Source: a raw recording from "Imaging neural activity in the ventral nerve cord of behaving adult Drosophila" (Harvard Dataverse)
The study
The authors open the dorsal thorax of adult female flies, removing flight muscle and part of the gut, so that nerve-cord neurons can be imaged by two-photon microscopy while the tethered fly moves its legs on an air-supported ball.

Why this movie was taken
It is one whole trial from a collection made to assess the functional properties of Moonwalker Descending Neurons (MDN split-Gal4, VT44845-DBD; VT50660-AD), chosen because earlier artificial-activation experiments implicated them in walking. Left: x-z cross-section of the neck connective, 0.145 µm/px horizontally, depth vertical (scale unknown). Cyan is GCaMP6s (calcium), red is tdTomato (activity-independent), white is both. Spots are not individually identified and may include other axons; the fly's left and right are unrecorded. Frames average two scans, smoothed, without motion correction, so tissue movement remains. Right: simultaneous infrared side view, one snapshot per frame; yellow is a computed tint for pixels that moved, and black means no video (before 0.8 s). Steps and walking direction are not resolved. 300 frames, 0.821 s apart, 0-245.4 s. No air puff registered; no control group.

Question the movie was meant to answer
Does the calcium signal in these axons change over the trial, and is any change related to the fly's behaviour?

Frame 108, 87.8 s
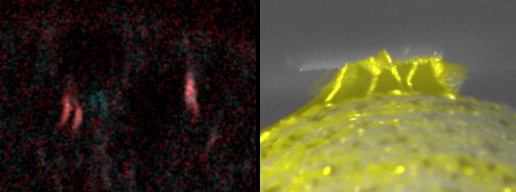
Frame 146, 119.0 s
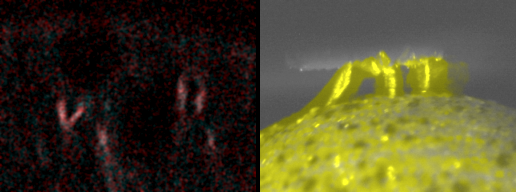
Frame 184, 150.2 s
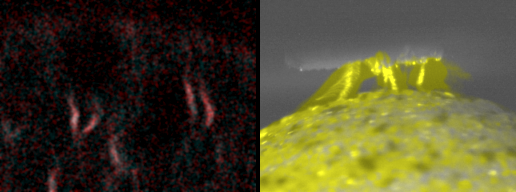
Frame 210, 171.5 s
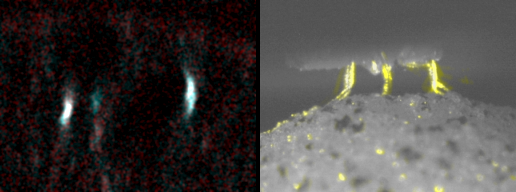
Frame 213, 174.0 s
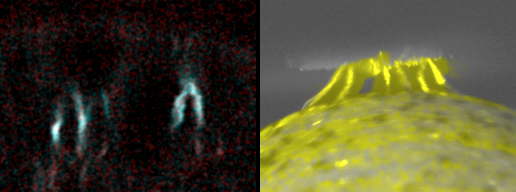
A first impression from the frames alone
Shared calcium bursts tend to start around a momentary slowing of the ball with bunched or steep legs, but only a minority of slowings recruit them. Seen: clear rises begin within about a frame of ball slowing at 64.8, 102.6, 171.5 and 197.8 s, often with steep, bunched or crossed legs. Slowings at 131.3 and 189.6 s bring none, vigorous spread-leg driving at 192.1 and 215-229 s goes with low calcium, and the jump at 18.9 s comes during strong driving. Known: forced firing of Moonwalker neurons drives backward walking. Inference: the bursts may mark a particular kind of slowing, such as one leading into a reversal or turn, while slowings without a burst may be simple pauses. Direction is unresolved here, and indicator lag hides whether firing leads or follows.

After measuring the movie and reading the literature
Bursts track reversals or turns more than slowing
In one recording the fly's backward-walking neurons brightened in 8 of 13 measurable intervals when the ball rolled backward, against 12 of 41 when it was still or rolled slowly forward, but turning predicted brightening about as well, and the reported link to slowing was weak here and absent from three other recordings.

The claim that bursts start at slowings is not established. In this trial 4 of the 5 largest bursts sit beside a slowing (34% expected, p = 0.054), but larger event sets give 50-56% against 39% (p = 0.10-0.31), and 0 of 3 other recordings show an excess. The test the reader's idea most needs, whether slowings with a reversal recruit more than those without, gives rises in 5 of 8 against 8 of 20 (p = 0.12), and is not significant in any other recording. Leg posture was judged only by eye, and whether firing leads movement cannot be tested here.

What is seen: Moonwalker axons on both sides brighten together several-fold (r = 0.97). The two slowings named as silent, at 131.3 and 189.6 s, are silent, and 4 of 34 slowings have a large onset.

Ball texture gives a signed rotation for 98 of 299 intervals. Calcium rises in 8 of 13 backward intervals against 12 of 41 still or slow-forward ones (p = 0.0035), and 6 of 16 onsets have a backward interval nearby, more than in any of 280 shifts. This survives dropping the start and widening the search, but not the strictest scores (2 of 5 against 8 of 29, p = 0.13) or the blue plane (2 of 5 against 1 of 13, p = 0.22). Turning does as well: yaw size correlates with calcium change here (rho 0.28, no shift as large) and in one of three others. Of the four named bursts, two (102.6 and 197.8 s) include backward rotation, the first with strong yaw; 64.8 s is mostly yaw and 171.5 s is not backward. In the other recordings the backward effect has the same sign in 3 of 3 and significance in 0 of 3; onsets show no backward excess in 3 of 3.

Processing could not easily create the bursts: red stays steady while the ratio changes several-fold, though frame-to-frame green and red changes share motion (r = 0.73) and each frame averages two scans. It could distort timing and direction: one snapshot per 0.82 s gives net displacement only, synchrony is good to about a frame, the fast intervals often fail to resolve, and the yellow tint enters the plane I registered. Fixed contrast and gamma can alter ratio sizes.

The cautious reading is that bursts in this one trial accompany reversals or turns more than slowing itself. The nearest work, the source paper (PMC6197219), already reports activity before brief backward walking. What remains, pauses that fail to recruit, follows from that and is not new biology.

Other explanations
1) Turning. |yaw| v calcium change: rho 0.28 (0 of 283 shifts), 0.24 with wider search (p = 0.018) in main; 0.19 (p = 0.014) in fly3_1612; null in the other two (p = 0.31, 0.68). As well supported as reversal, and not separated from it, since many backward intervals also carry yaw. About 40% as an equal or larger contributor (not exclusive).
2) Chance alignment with frequent slowings (34 in 300 frames). Fits the slowing claim itself (p = 0.05-0.31); about 20% that the backward excess in main is also a fluke, given non-significant repeats.
3) Halting. In main the two named pauses are silent; in 170502_fly1 calcium stays 3-4.8x through most of a 38-frame standstill (frames 214-251) yet falls in another (173-180); fly3_1612 is mixed, 6 of 9 standstills falling and 3 of 9 holding up. Not excluded as a second mode.
4) Sensory drive or arousal: puffs are followed by rises in fly3_1643 (0.82 log units, 23 puffs, shift sd 0.11) and fly3_1612 (0.48, 5 puffs, p = 0.007). Swapping lists gives 0.07 (p = 0.18) one way, but 0.71 (p = 0.003) the other way, so that control is imperfect. No puff in main.
5) Tissue motion: unlikely (<5%); see full report.

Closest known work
Nearest: PMC6197219 (opened, passages): same data collection, neurons and method; backward-walking link on 900 events per side. Left over here: two pauses without a burst and 4 of 34 slowings with a large onset in one trial, which follow from the published link and are not new biology.
PMC7710706 (opened, passages): MDN activation and downstream leg circuits; no spontaneous MDN recording in the passages read.
PMC13001486 (opened, part): preprint; gap-junction synchrony of MDNs needed to start backward walking; fits bilateral bursts.
PMC11446846 (opened, passages): halt neurons FG/BB do not suppress MDN-driven backward walking; no MDN recording in the passages read.
PMC9605690 (opened, passages): descending population; few encode resting; backward walking too rare to analyse.
PMC6097840 (abstract only): larval MDNs activate backward and inhibit forward locomotion.

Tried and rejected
My first draft said bursts mark reversals rather than turns; withdrawn after the yaw shift test. Plain translation matching gave only 15 usable pairs in main, so I used spherical registration. Narrow rotation limits clipped answers and were widened. Strict onset detection found 5 events, so three looser thresholds were used; the thresholds and categories were chosen after seeing the data, with no correction for multiple tests. The blue plane resolves only 25 intervals. Ball tint is only a rough speed proxy (rho with rotation 0.50-0.84).

